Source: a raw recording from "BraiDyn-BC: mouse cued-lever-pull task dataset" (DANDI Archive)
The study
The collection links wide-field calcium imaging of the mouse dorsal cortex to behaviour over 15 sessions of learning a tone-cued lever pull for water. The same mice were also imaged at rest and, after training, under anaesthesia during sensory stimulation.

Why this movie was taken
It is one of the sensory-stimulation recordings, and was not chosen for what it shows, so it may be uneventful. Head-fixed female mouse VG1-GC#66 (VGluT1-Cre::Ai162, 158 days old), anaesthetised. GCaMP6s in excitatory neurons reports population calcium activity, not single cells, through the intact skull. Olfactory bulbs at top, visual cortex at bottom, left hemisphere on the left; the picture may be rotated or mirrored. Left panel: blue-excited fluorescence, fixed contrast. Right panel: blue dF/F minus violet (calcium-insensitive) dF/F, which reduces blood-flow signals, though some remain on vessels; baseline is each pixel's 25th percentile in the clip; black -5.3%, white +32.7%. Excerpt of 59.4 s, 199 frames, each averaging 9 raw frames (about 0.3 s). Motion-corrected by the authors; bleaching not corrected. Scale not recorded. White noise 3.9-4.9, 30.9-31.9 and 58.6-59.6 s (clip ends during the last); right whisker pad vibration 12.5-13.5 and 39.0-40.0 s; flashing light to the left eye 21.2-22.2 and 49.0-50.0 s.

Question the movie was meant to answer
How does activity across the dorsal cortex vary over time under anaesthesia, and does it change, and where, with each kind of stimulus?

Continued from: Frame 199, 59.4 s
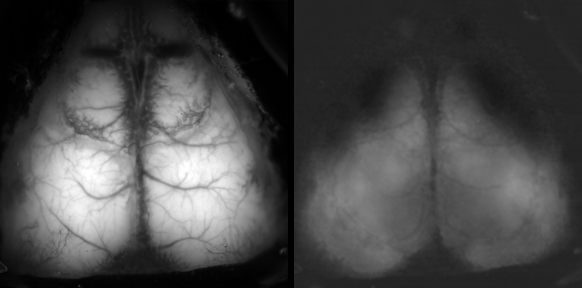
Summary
Recurrent, callosal and thalamic connections probably let excitatory neurons in the anaesthetised cortex sustain activity briefly before falling silent together. GCaMP6s reports this as slow cycling, with peaks about 3 s apart and closely mirrored across the hemispheres. Activity shifted from frontal-lateral to visual cortex by 1.8 s and became nearly global by 3.0 s. Two areas held long active states in which bursts probably summed through slow indicator decay: posterior cortex at 15-21 s, with visual cortex peaking at 20.7 s, and frontal-lateral cortex at about 47-54 s. Deep quiet phases came near 9.6, 26.4, 38.7, 42.6 and 55.8 s, the deepest at 42.6 s. Their staggered regional timing supports a neuronal cause; the midline sinus is no control, since its signal follows cortex at about half size, probably through scattered light.

Recovery had no single starting point, but the frontal-lateral band often returned to baseline first (2.4, 9.9, 26.7, 35.4 s) before a stronger medial-posterior rise. Medial and right posterior cortex led at 38.7-39.3 s and left visual cortex led the rise after 35.4 s. Paired central patches, probably limb or trunk somatosensory cortex, often outlasted or lagged their neighbours. The clip ended in a broad posterior-central up state (58.5-59.4 s).

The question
The movie clearly answers how activity varies: regional networks switch on and off over roughly one to several seconds (compare 0.0, 16.5, 27.3, 42.6 and 59.4 s). It only partly answers the stimulus question. Noise met a falling posterior cortex at 3.9-4.8 s but rising ones at 30.9-31.5 and 58.5-59.4 s. Vibration gave no clear left barrel response (12.6-13.2, 39.3-40.5 s); right posterior cortex had begun to recover just before the second vibration. Left-eye light raised no right visual response during flashing (21.3-22.2, 49.2-49.8 s), and both lights were followed within about 0.5 s by a collapse that could be chance or early termination. In a recording of the same mouse two days earlier, one light was accompanied by a rise in right visual cortex while the left fell, so the preparation can show a crossed response. Evoked slow waves depend on time since the last spontaneous one (PMC9722264), so with two or three trials small, brief or state-dependent responses remain possible.

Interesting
1. Frontal-lateral cortex is at times low when posterior cortex is high (16.5, 59.4 s) and the reverse (52.2 s), yet over the whole clip the two correlate weakly and positively, and they rise together at 44.4 s. Partly independent networks with shifting phase explain this better than competition. I am confident there is no fixed opposition, not of the mechanism. Lagged correlations over longer recordings, then silencing one network, would test it.

2. The central patches keep their own timing: they brighten nearly alone at 41.7-42.0 s and join late at 57.9-59.4 s. They may differ in recurrent excitation or recovery time. I am fairly sure of the pattern and unsure of their identity. Limb mapping in the same mouse, with electrode recordings of up and down states, would help.

3. Some events are local and mostly one-sided: left visual at 35.4 s, right lateral at 40.2-40.5 s (about twice the left), right visual at 53.7-54.0 s. Only the first was promptly followed by bilateral activity. In mice lacking a corpus callosum, slow-wave activity is less synchronous between hemispheres (PMC5174115), so recruitment may depend on the other side's excitability. I hold this weakly; faster bilateral imaging with callosal silencing would test it.

